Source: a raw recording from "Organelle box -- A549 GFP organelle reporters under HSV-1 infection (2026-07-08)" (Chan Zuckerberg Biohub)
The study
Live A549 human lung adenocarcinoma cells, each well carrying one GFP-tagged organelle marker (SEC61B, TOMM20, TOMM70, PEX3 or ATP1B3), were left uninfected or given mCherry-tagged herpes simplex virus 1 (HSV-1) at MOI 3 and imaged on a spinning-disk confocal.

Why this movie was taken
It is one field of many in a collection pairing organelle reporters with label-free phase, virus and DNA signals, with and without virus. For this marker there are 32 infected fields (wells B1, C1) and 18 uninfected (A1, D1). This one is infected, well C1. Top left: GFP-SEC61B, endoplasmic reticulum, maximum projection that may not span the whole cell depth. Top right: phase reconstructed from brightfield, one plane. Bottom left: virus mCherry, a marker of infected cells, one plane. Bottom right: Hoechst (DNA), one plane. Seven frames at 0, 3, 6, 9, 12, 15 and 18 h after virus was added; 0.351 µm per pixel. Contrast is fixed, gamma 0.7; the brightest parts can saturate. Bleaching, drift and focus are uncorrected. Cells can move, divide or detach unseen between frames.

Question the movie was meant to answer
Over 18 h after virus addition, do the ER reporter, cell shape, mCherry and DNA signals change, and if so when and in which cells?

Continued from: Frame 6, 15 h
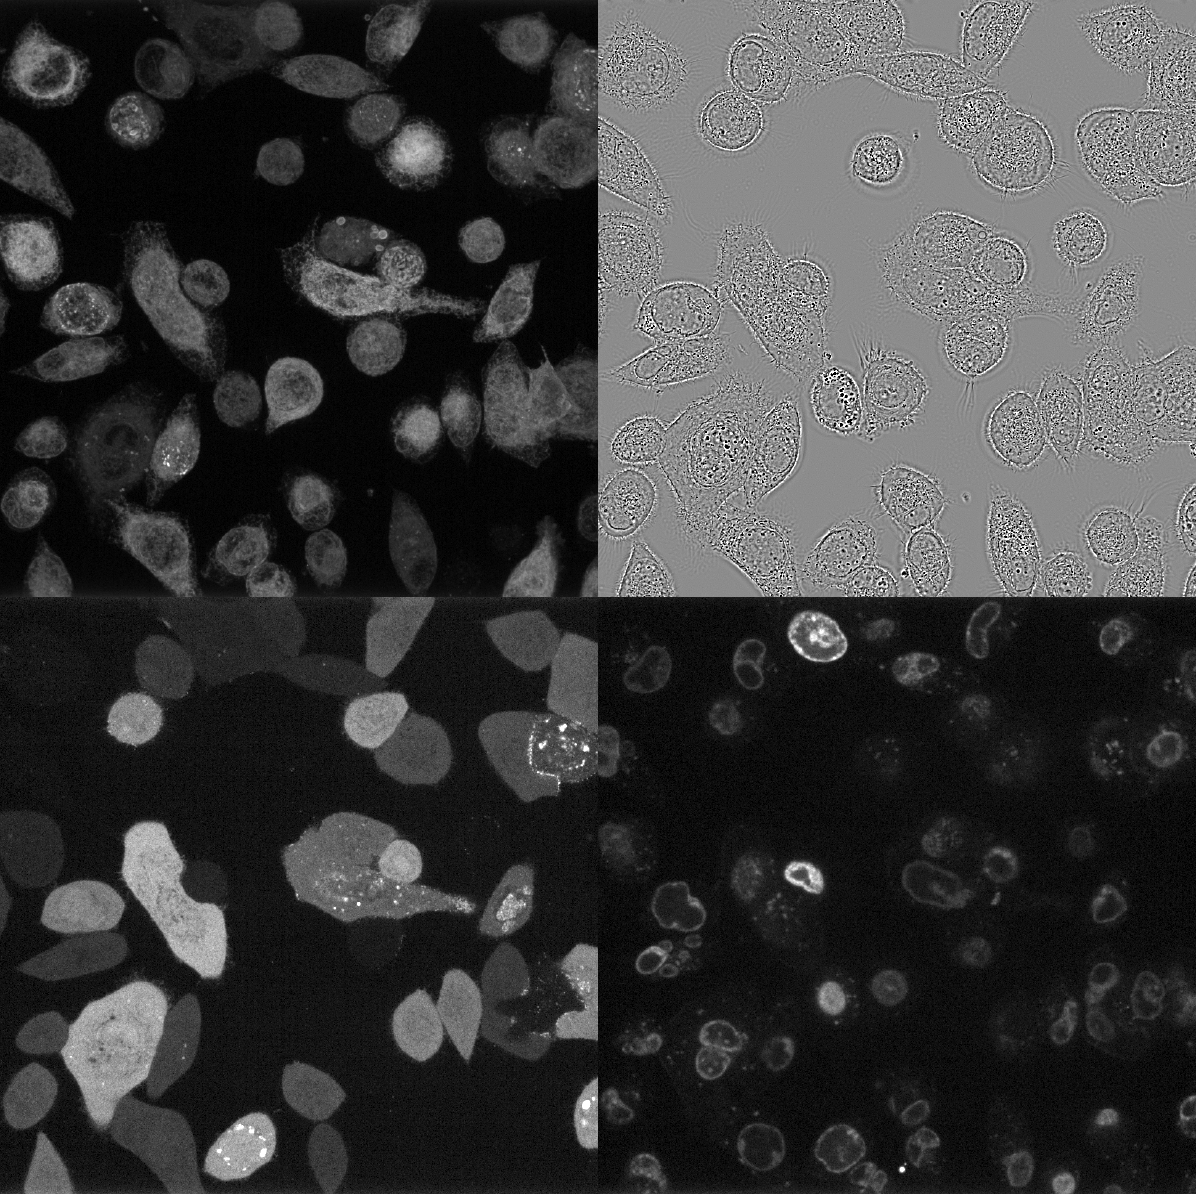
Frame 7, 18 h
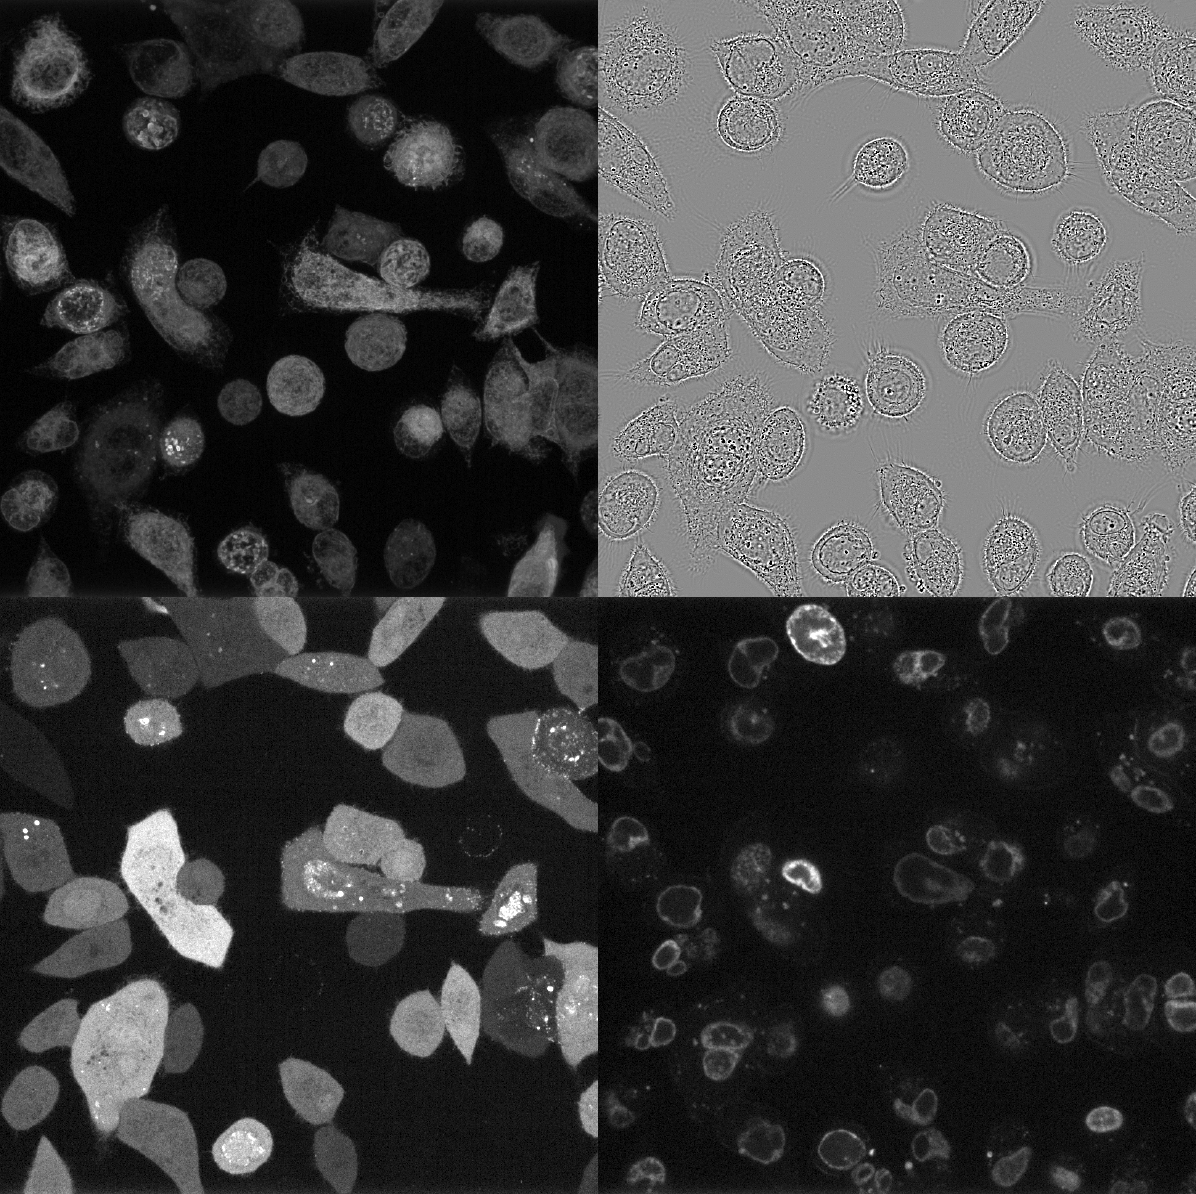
Viral protein is still accumulating, and some of it now appears outside the cells making it. The round cell without cytoplasmic mCherry now carries a nearly complete ring of puncta at its margin, about fifteen where there were seven, and another is faintly dotted. The likeliest reading is tagged particles released by neighbours sticking to their surfaces, which favours virions over mere aggregates for some puncta.

Intranuclear clustering is also growing: the central cell's puncta now concentrate over its nucleus, the spindle cell's cluster is denser, the upper-left round cell has gained large clumps, and the once mCherry-poor cell near the right edge now has clumps over its rimmed nucleus. These fit nuclear assembly, but some tagged capsid proteins also form nuclear aggregates that often lack capsids (PMC3432071). DNA rims persist in about half the measurable nuclei, against almost none in uninfected fields.

The central cell and its upper neighbour now have different mCherry levels across a sharp border, so they probably overlap rather than having fused. SEC61B gathers into bright blobs where a spindle cell and the bottom cell have rounded, mostly over their nuclei, though the central cell keeps its network. The blobs and mCherry clumps do not coincide in the upper-left cell, so ER remodelling and viral protein clustering look separate.

At least five cells, mostly round, still lack diffuse mCherry; resistance, delay or weak expression remain possible, and abortive HSV-1 infection is known in single fibroblasts (PMC6570482).

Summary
HSV-1 turns these A549 cells into virus factories one at a time. In other work, its DNA is copied in the nucleus, and its glycoproteins are made on the ER that SEC61B marks. At 0 h the cells are mostly spread, with textured nuclei and no detectable mCherry. Some retract by 3 h and many by 6 h, when the first two or three mCherry cells appear, so shape changes before viral protein is visible. By 9 h about seventeen cells are positive and DNA rims surround dark interiors, probably because growing replication compartments push host chromatin outward (PMC6832731). About thirty are positive at 12 h and more than four-fifths at 15 h, when late responders show the same nuclear change. Meanwhile several infected cells re-spread and rebuild lacy ER, while from 12 h SEC61B clumps in others, mostly over nuclei. By 18 h mCherry clusters overlie some nuclei, and puncta ring a cell lacking diffuse mCherry, suggesting released particles. Few cells clearly died.

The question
Yes, all four signals change, and uninfected wells show that most of this follows virus addition. ER-covered area falls from 71% to 52% at 6 h and 43% at 18 h, and two other infected fields fall too; two uninfected fields rise to 95% and 85% as cells spread and multiply. Nuclear counts stay near forty here (40 to 44) but rise from 28 to 43 and 21 to 38 uninfected, so growth has largely stopped. mCherry appears at 6 h, spreads through most of the field by 15 h and brightens to 18 h. Strongly hollow nuclei appear at 9 h in half of measurable mCherry-positive cells and in no negative ones, and are almost absent uninfected. SEC61B compacts as cells round, returns as network in some and clumps from 12 h in others. Slight rim sharpening at 3 h also occurs uninfected. Hoechst dims more than in uninfected wells, so bleaching alone is not the cause, but one plane cannot separate defocus from DNA change. Untracked mCherry-negative rounding cannot be assigned to infection of that cell, and three-hour gaps blur identity and onset.

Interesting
1. Puncta and diffuse mCherry are uncoupled. The central cell has many puncta at 9 h while its brighter neighbour is smooth, and nuclear clusters appear later in only some cells. Assembly may depend on infection stage rather than protein amount, or puncta may be aggregates, as some tagged capsid proteins form (PMC3432071). Moderate confidence; stain capsids and use correlative electron microscopy.

2. At least five cells, mostly round, lack diffuse mCherry at 18 h; most have dim or compact nuclei without a clear hollow rim. One was still spread at 12 h, rounding at 15 h and spherical at 18 h. Infection may have stalled, or neighbours' signals may round cells; uninfected wells argue against imaging stress alone. Low confidence on cause; stain for ICP4 and viral DNA, and test virus-free conditioned medium.

3. SEC61B clumps over nuclei from 12 h in infected cells here and in other infected fields, without matching mCherry clusters. Nuclear-envelope folding or ER pressed on the nucleus would both fit. Moderate confidence that it is infection-linked, low on structure; image in 3D with a lamin stain.

4. Puncta outline one mCherry-negative cell, sparsely at 15 h and as a near-complete ring at 18 h, suggesting virions stuck to its surface. Moderate confidence that they are peripheral, low that they are infectious; image in 3D, wash with heparin and follow for new expression.

